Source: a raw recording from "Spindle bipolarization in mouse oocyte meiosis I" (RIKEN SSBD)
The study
The authors ask how oocytes, whose spindles form without centrosomes, give the spindle two poles in meiosis I and meiosis II, and test the part played by kinetochores and by Prc1, a crosslinker of antiparallel microtubules.

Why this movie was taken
It is one recording of a three-condition set: control, Prc1 RNAi, and Prc1 RNAi with siRNA-resistant Prc1 added back. This one is Prc1 RNAi without add-back. It was not selected for what it shows and may be uneventful. Left panel: EGFP-Map4 (microtubules, green) and H2B-mCherry (chromosomes, magenta), confocal maximum projection of 11 planes 4 µm apart, so depth is lost. Right panel: transmitted light, middle plane only. The field is 53 µm wide, so the whole oocyte may not be in view. 179 frames about 4.99 min apart, 0 to 888.4 min; the stage at the first frame is not recorded. Whole-field jumps are probably the microscope re-centring. Images are smoothed, gamma 0.8, with fixed contrast per channel; a weak channel may show mostly background, and bleaching is uncorrected. 31 frames are missing and black; the left panel can also be black while the right shows an image, as in the last usable frame.

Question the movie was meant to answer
With Prc1 targeted by RNAi, how do the microtubules and chromosomes of the oocyte behave over time, and does this differ from control and add-back oocytes?

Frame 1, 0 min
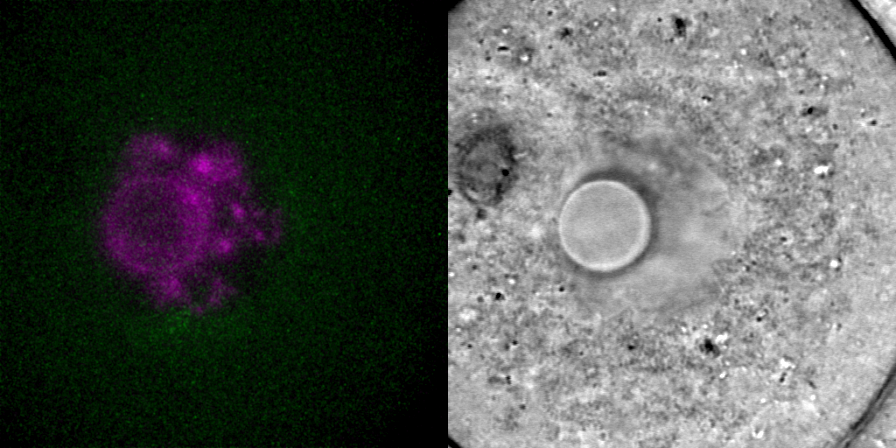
This is a mouse oocyte still in prophase I of meiosis, with its large nucleus, the germinal vesicle, apparently intact. Transmitted light shows a smooth, granule-free nuclear region about 20 µm across holding one round nucleolus of roughly 10 µm. H2B-mCherry shows chromatin wrapped around the nucleolus as a rim, with brighter clumps across the rest of the nucleus. These are probably bivalents, paired homologues beginning to condense, and their brightest spots may be clustered pericentromeric heterochromatin. EGFP-Map4 is faint and diffuse in the cytoplasm and weaker in the nucleus, so the nuclear envelope probably still acts as a barrier. A slight Map4 enrichment beside the nucleus could be microtubules around an acentriolar organizing centre, but it barely exceeds background. No spindle exists yet.

In normal mouse oocytes, Cdk1 activation breaks down the envelope, microtubules grow around the chromosomes, and motors and crosslinkers sort them into a bipolar spindle over hours, without centrosomes. The spindle then moves to the cortex, homologues separate, a small polar body is expelled, and the oocyte arrests in metaphase II. Prc1 bundles antiparallel microtubules, so the RNAi tests whether it helps kinetochores establish two poles. How far Prc1 is depleted here cannot be seen.

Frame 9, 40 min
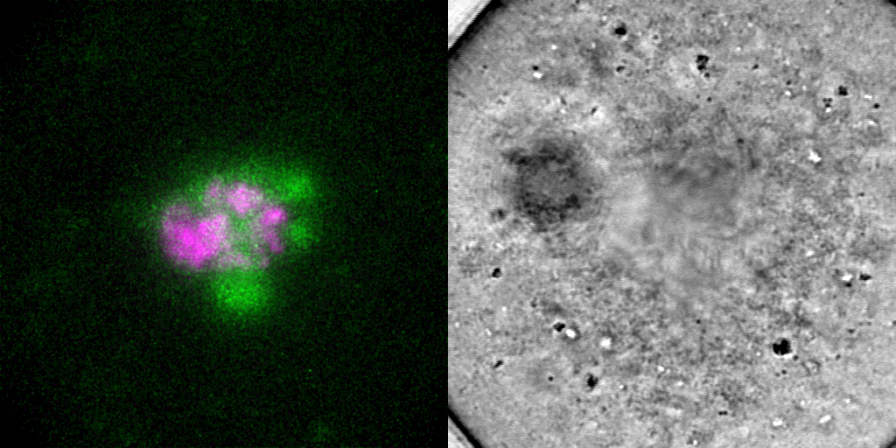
The oocyte has resumed meiosis: its germinal vesicle broke down between 25 and 30 min, exposing the chromosomes to the cytoplasm. Before that, by 20 min, Map4 had gathered into three patches outside the still-rounded nucleus. They are probably microtubules around acentriolar organizing centres activated by rising Cdk1 activity. The largest lies where the faint enrichment was at 0 min, which supports that reading. The outlying patch was closer to the nucleus by 25 min, perhaps drawn in by dynein.

The nucleolus looked smaller at 25 min, though a focus change could contribute, while Map4 was still excluded from the nucleus. By 30 min the nucleolus and nuclear outline are gone and the chromatin has already drawn together into brighter clumps, consistent with condensing bivalents, while the Map4 patches still lie beside it. By 40 min the chromatin spans about 15 µm instead of 22 µm, and Map4 surrounds and penetrates it, so microtubules are probably growing among the chromosomes. Breakdown and chromatin gathering therefore come first and microtubule entry follows within about 10 min. No poles or spindle axis exist yet. Microtubule assembly has started under Prc1 RNAi; whether sorting into two poles is impaired remains untested.

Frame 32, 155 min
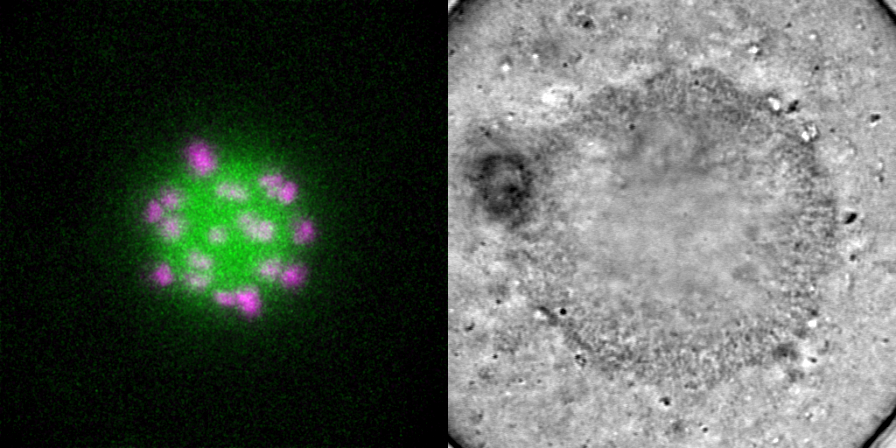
The oocyte has built an apolar ball of microtubules and spread its bivalents over it, an early prometaphase arrangement. By 60 min the separate Map4 patches have given way to one cloud around still-clumped chromatin, so the organizing centres have probably merged or dispersed. The quickest change follows: by 80 min Map4 fills a brighter, rounded mass and the chromosomes have separated into distinct bodies, many at its edge. From 100 to 155 min they shift only modestly, over about 20 µm. Those overlying the centre may lie on its upper or lower surface, as depth is lost. Growing microtubules and chromokinesins probably push the arms outward.

Around the ball, granular cytoplasm sharpens into a ring about 35 µm across, probably mitochondria and ER gathering around a granule-poor zone.

No axis or poles are visible about two hours after envelope breakdown. Normal mouse oocytes can also be apolar then, so this is not yet evidence of a Prc1 defect.

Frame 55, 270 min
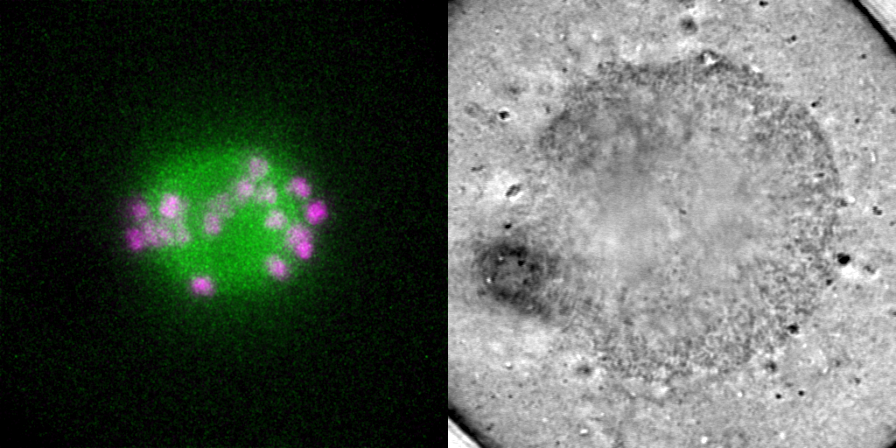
The oocyte keeps its apolar ball for over an hour more, then appears to start breaking its symmetry. From 155 to 230 min the bivalents stay scattered over a nearly round Map4 mass, making only small shifts. By 250 min they have begun to leave one side of it. By 270 min most lie in a broad band across the microtubules, about 22 µm long, with chromosome-poor Map4 regions on either side and one bivalent straggling beyond it.

This resembles the prometaphase belt, in which bivalents ring the middle of a spindle as its two ends begin to form. Motors are probably sorting the microtubules while chromokinesins and early kinetochore attachments move the bivalents. However, the dark round inclusion beside the ball, probably an oil droplet or vacuole, also moved about 15 µm, some 40° around the ball, after 230 min, so rotation may have changed the viewing angle.

The Map4 mass is still only about 22 by 20 µm and lacks focused poles four hours after envelope breakdown. At the same age the single control and add-back oocytes of this set already had elongated spindles, about 32 by 20 and 36 by 17 µm. That fits slow bipolarization under Prc1 RNAi, but with one oocyte per condition it cannot separate a Prc1 effect from variation between oocytes.

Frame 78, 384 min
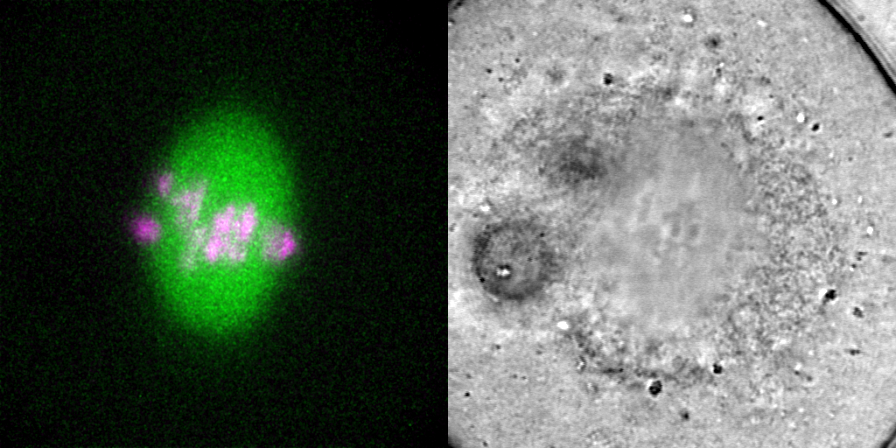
The oocyte converts its rounded microtubule mass into a bipolar, barrel-like spindle. The belt is nearly edge-on by 289 min. From 309 to 344 min Map4 then extends on both sides of it, and by 384 min the mass has grown to about 27 to 29 µm along its axis and is brighter. Motors are probably sliding antiparallel microtubules apart as more polymer assembles. The dark round inclusion moved only a few micrometres relative to the spindle, so whole-cell rotation is an unlikely cause, and the belt inferred at 270 min now looks genuine.

From 329 min many bivalents appear stretched along the spindle axis. This suggests that kinetochores are pulling homologues toward opposite ends, although attachments are not visible. By about 350 to 384 min the bivalents gather at the equator within roughly 8 to 11 µm of the axis, with some remaining at the spindle's edge.

The ends stay broad and rounded. Bipolarity has therefore emerged under Prc1 RNAi roughly five hours after envelope breakdown. The control reached the same length-to-width ratio about 2.5 hours after breakdown and the add-back oocyte within about 1.6 hours. In other mouse oocytes kinetochore-recruited PRC1 promotes KIF11-driven bipolarization (PMC12214816), so a Prc1-dependent delay is plausible, but single oocytes and unknown residual Prc1 leave it unproven.

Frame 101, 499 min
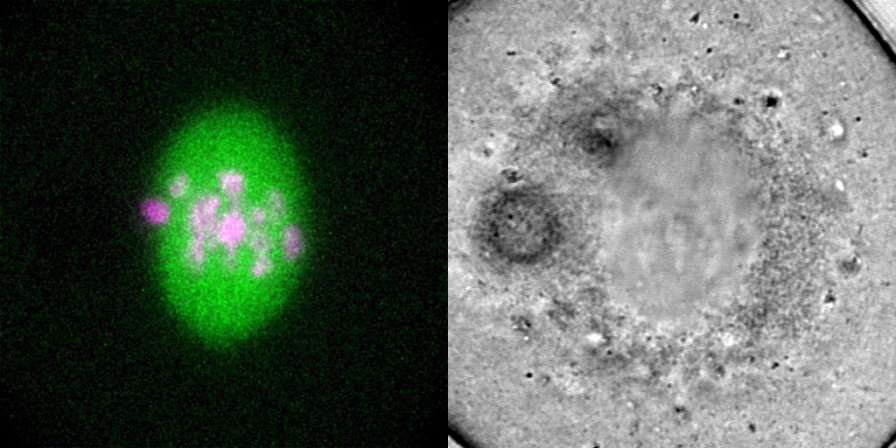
The oocyte stays in late prometaphase I, and its bivalents lose some of the alignment they had just gained. Having drawn to about 8 µm along the axis at 379 min, as narrow as the plate in the control, they spread to about 14 µm by 424 min and then vary between about 9.5 and 12 µm up to 499 min. The spindle becomes slimmer and more tapered by 424 to 439 min, then broadens again, to about 18 µm. Its length stays near 30 µm, so Map4 shows little net elongation. Tilt could explain part of this change, and the ends remain broad.

One bivalent lies well toward one pole at 424 min and another toward the opposite pole at 439 min. At least one remains outside the spindle's flank in every frame, though its identity is uncertain. Kinetochores are probably still correcting attachments, which could keep the spindle checkpoint active.

No homologues have separated nearly eight hours after envelope breakdown. The spindle also stays at the oocyte's centre, its poles about 20 µm from the surface, whereas the control and add-back spindles came within about 3 and 7 µm of it before anaphase. Loose alignment could reflect weak antiparallel bundling, but the differences from the other two oocytes are small, and one oocyte each cannot tie them to Prc1 RNAi.

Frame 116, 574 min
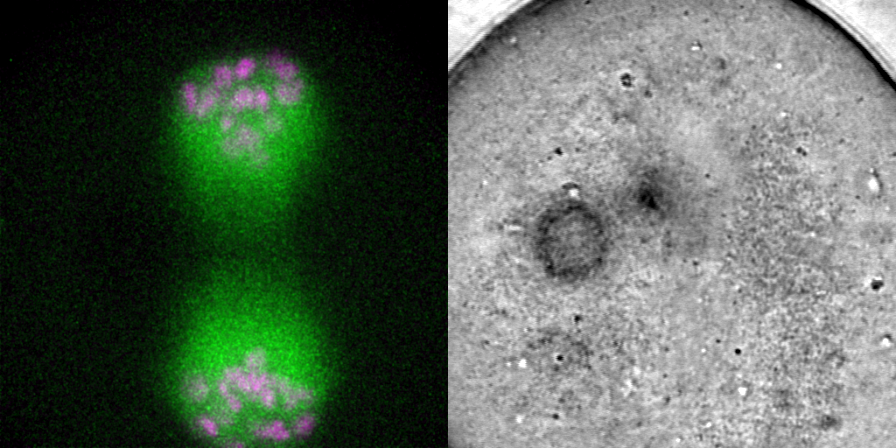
The oocyte has entered anaphase I: its homologues separated between 564 and 569 min, roughly nine hours after envelope breakdown and 90 to 110 min later, counted from breakdown, than in the single control and add-back oocytes. Until then the bivalents remained stretched along a spindle about 28 to 30 µm long, and one stayed outside its flank. APC/C and separase have therefore probably cut arm cohesin despite this misalignment; the checkpoint was satisfied or too weak to prevent it. The flank chromosome cannot be traced afterwards.

Anaphase began with the spindle still near the oocyte's centre. By 574 min the two chromosome sets are about 35 µm apart and Map4 spans more than 45 µm, so the spindle itself has lengthened as well as the chromosomes moving to its ends. Both sets are broad, and a few chromosomes trail one of them at 569 min.

Map4 fades widely between the sets, to about a fifth of its level in the half-spindles, where Prc1 normally bundles antiparallel microtubules. In the control and add-back oocytes, Map4 at a similar separation stays bright up to a narrow dark line at the midzone. This broad fade is what a midzone weakened by Prc1 loss would look like, although Map4 does not report overlaps directly. No furrow or polar body is visible.

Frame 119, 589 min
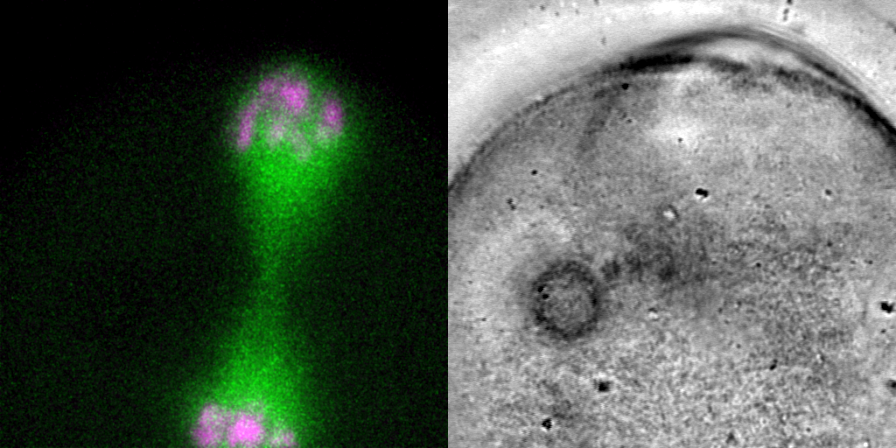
The oocyte has moved into late anaphase I, driving its whole spindle outward until one chromosome set lies about 3 µm beneath the cortex, while the central spindle thins to a narrow waist. The sets move only a few micrometres further apart, to about 38 µm. The Map4-labelled waist narrows from about 11 to 5 µm, mostly by 584 min. Both sets also look more compact, though one remains cut off.

Such movement after anaphase onset is known in normal mouse oocytes, where actin propels the spindle into the cortex and can make up for failed earlier migration (PMC6168559). Here it probably compensates for a spindle that had stayed central. The cortex near the outer set acquires a fold from 584 min, suggesting early deformation, but no closed furrow or polar body is visible.

The waist still lies about 25 µm below the surface, far from this deforming cortex, whereas in the control and add-back oocytes it sits at the neck of the polar body. Its Map4 also stays faint, about 20 to 30% of the half-spindles, with no sharp bright-flanked midzone like theirs. Residual Prc1 or other crosslinkers may hold this connection, but it remains weak.

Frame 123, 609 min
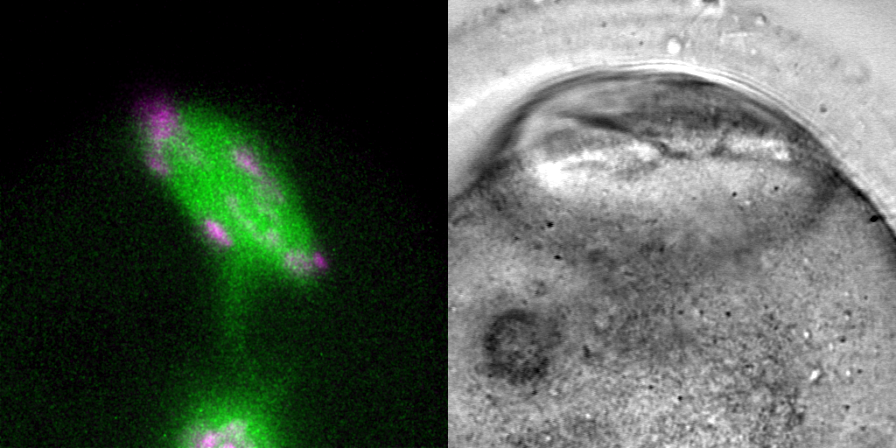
The oocyte is probably attempting to cut off a first polar body while its outer chromosome set is already reorganized by a new, spindle-like microtubule array. From 594 min transmitted light shows a curved boundary around clear cytoplasm beneath the cortex. By 609 min it is a lens-shaped dome about 40 µm wide, notched at its edges, probably where an actomyosin furrow is ingressing. The central spindle leaves this region only as a thin, fading Map4 bridge, and no complete boundary encloses the outer set. The control and add-back oocytes, by contrast, already had a sharply bounded polar body 10 to 20 min after anaphase was first seen.

The outer chromosomes, clustered at 589 min, spread apart by 599 min. By 609 min they lie along a Map4 array about 30 µm long, oblique to the anaphase axis, with some at its ends rather than on a plate. Microtubules are probably being nucleated and sorted around the chromosomes as anaphase microtubules disassemble, so they can still be built into an elongated array under this RNAi treatment. The inner set still looks compact but is mostly cut off. The dome is not much wider than the control's polar body, about 34 µm, so its width alone does not show an oversized one.

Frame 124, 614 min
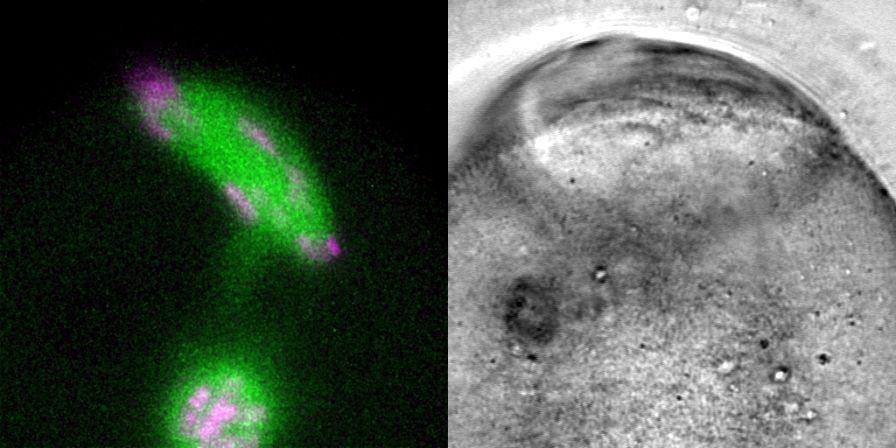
The oocyte now carries two unlike microtubule systems: its outer chromosome set keeps a long, bowed array, while its inner set sits in a small ball. A shift of the field brings more of the inner set into view, showing separate chromosome bodies across a rounded Map4 mass about 12 µm wide. Chromatin-driven nucleation probably surrounds these chromosomes, perhaps the start of a meiosis II spindle, but no poles are evident.

The outer array lengthens slightly, from about 30 to 33 µm, and curves with the cortex, so continued sliding or confinement may be bending it. Its chromosomes remain along its flanks and ends. The control also built an elongated array in its polar body beside a rounder one in the oocyte, so this contrast need not come from Prc1 RNAi. The Map4 bridge is fainter and more diffuse, so the central spindle is probably disassembling.

The dome's inner boundary is now a smoother arc, yet much of the array projects beneath it, so the furrow has probably not closed around this set, although the boundary may curve through depth.

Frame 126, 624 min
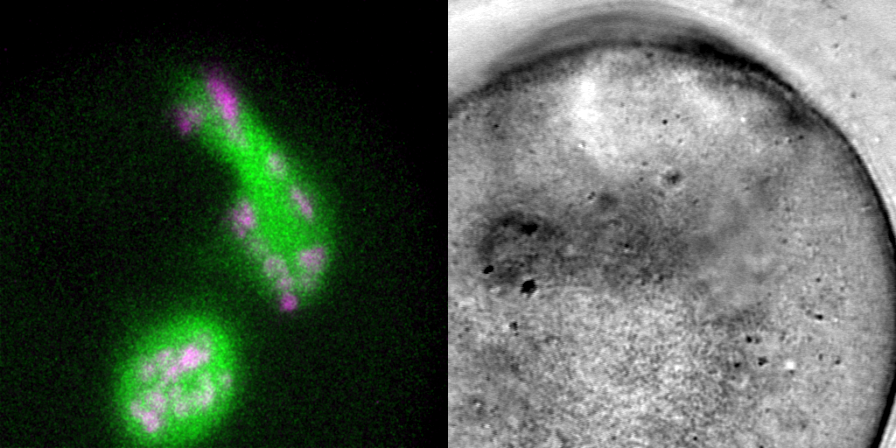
The oocyte now appears to hold both chromosome sets in its main cytoplasm, so polar body extrusion has probably failed or been reversed. The dome flattens by 619 min to a thin crescent outside a continuous, rounded cortex, and by 624 min the whole outer array lies beneath that cortex, although a focus change could exaggerate the flattening. An actomyosin furrow that failed to seal would explain it. A weak Prc1-dependent midzone, and a waist that stayed deep below the furrowing cortex, are both possible causes. The control and add-back oocytes each kept a closed polar body from the same stage onward, which makes Prc1 loss a reasonable suspect, but one oocyte per condition does not prove it.

The outer array stays about 30 µm long but swings roughly 30° inward, bringing one end closer to the inner set. It narrows near its cortical end, with chromosomes still scattered along it, so no plate has formed. The inner Map4 ball grows to an oval of about 19 by 14 µm without clear poles, probably by continued chromatin-driven microtubule assembly. The Map4 bridge is no longer discernible, so the anaphase central spindle has probably disassembled, leaving two separate arrays.

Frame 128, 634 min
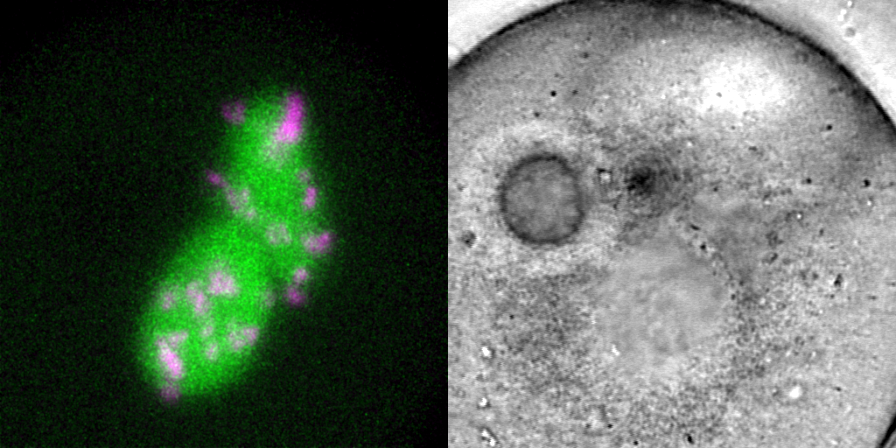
The oocyte is bringing its two chromosome-bearing microtubule arrays together inside one cytoplasm. The gap of about 6 µm between them closes, and by 634 min the outer array's inner end lies against the side of the inner mass. Overlap at different depths could mimic contact. The outer array's cortical end now lies nearly 10 µm beneath the surface instead of about 3 µm, and no dome or furrow remains, which supports failed polar body extrusion. Cytoplasmic recoil after furrow regression, or motors linking microtubules from the two arrays, could draw them together.

The outer array shortens from about 30 to 25 µm, or tilts, while the inner ball becomes an oval about 22 µm long, probably through further chromatin-driven assembly and early sorting. Both chromosome sets stay scattered and mostly distinct, so fusion into one spindle is not established. The round inclusion that has accompanied the spindle from the start is now in sharp focus, about 10 µm across. It lacks H2B and Map4 signal, so it is probably a droplet or vacuole and not a nucleus.

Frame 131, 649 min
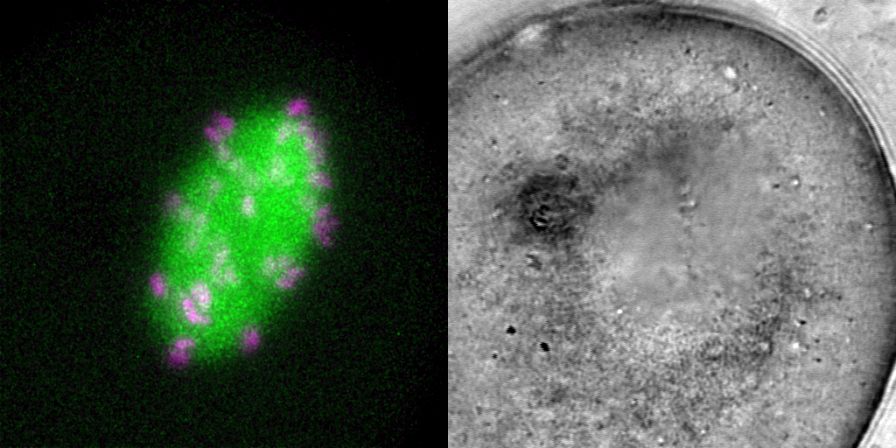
The oocyte has probably merged its two microtubule arrays into one mass carrying both chromosome sets, making the fusion left open at 634 min likely. The notch between the arrays is shallower by 639 min and nearly gone by 644 min. By 649 min Map4 forms one oval, shortened from about 39 to 32 µm and about 18 µm wide. A single granule-poor zone in transmitted light also argues against mere overlap in depth. Motors and crosslinkers probably pull and interlink microtubules where the arrays touch.

The two chromosome sets can no longer be told apart: chromosomes are scattered over the oval, many along its edges and ends. The mass has a long axis but no equatorial plate or focused poles, resembling the earlier prometaphase ball. With the cortex smooth and no polar body visible, the oocyte probably enters meiosis II with both products of anaphase I in one spindle. Fusion under this RNAi shows substantial microtubule crosslinking persists, but not whether residual Prc1 provides it.

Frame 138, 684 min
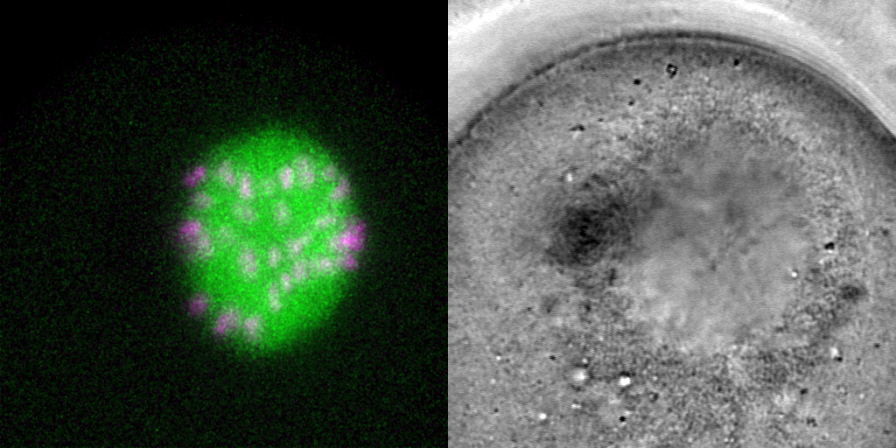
The oocyte compacts its fused microtubule mass into a rounder body, probably as crosslinkers and motors draw together the two former arrays. The Map4 mass keeps its length of about 31 µm through 659 min, then by 669 min shortens to about 26 µm and widens to 20 µm, changing little afterwards. Its projected area stays similar, so rearrangement is likelier than net microtubule loss, although tilting in depth could contribute.

The chromosomes are resolving into smaller, more separate bodies. Roughly 25 to 30 are distinguishable at 684 min, more than the 20 sister-chromatid pairs expected in one set, which supports both sets sharing this mass, unless sisters have separated early.

By 684 min the chromosomes have largely left both ends of the mass, exposing Map4 caps, with several still at one edge. This may begin a broad belt like that at 270 min, but there is no metaphase plate or focused pole. Microtubule sorting thus appears to be restarting in meiosis II under Prc1 RNAi.

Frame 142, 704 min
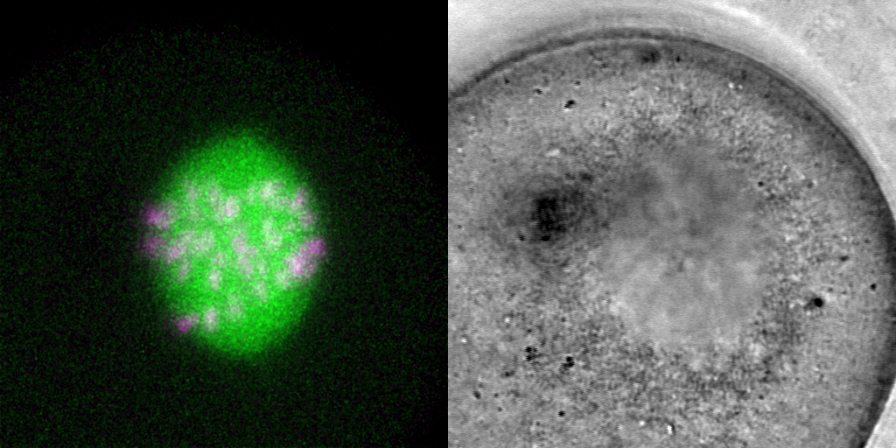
The oocyte continues to sort its shared meiosis II microtubule mass toward two ends, though slowly and without reaching a plate. The chromosomes withdraw gradually from one end, so the exposed Map4 cap there deepens from about 4 to 6 µm, while the mass stays near 26 by 20 µm. This strengthens the belt reading at 684 min. The chromosomes are therefore moving within a fairly stable microtubule body, probably pushed by chromokinesins and drawn along microtubules by their kinetochores. The dark round inclusion keeps its place beside the mass, making a large rotation of the whole oocyte an unlikely explanation.

Withdrawal is uneven: the other end is clear on one side, but a few chromosomes still line its opposite flank. The belt narrows from about 20 to 16 µm along the axis, and some of its chromosomes look elongated that way, which may reflect early kinetochore pulling. Both ends remain broad, so pole focusing is not yet evident under this RNAi treatment.

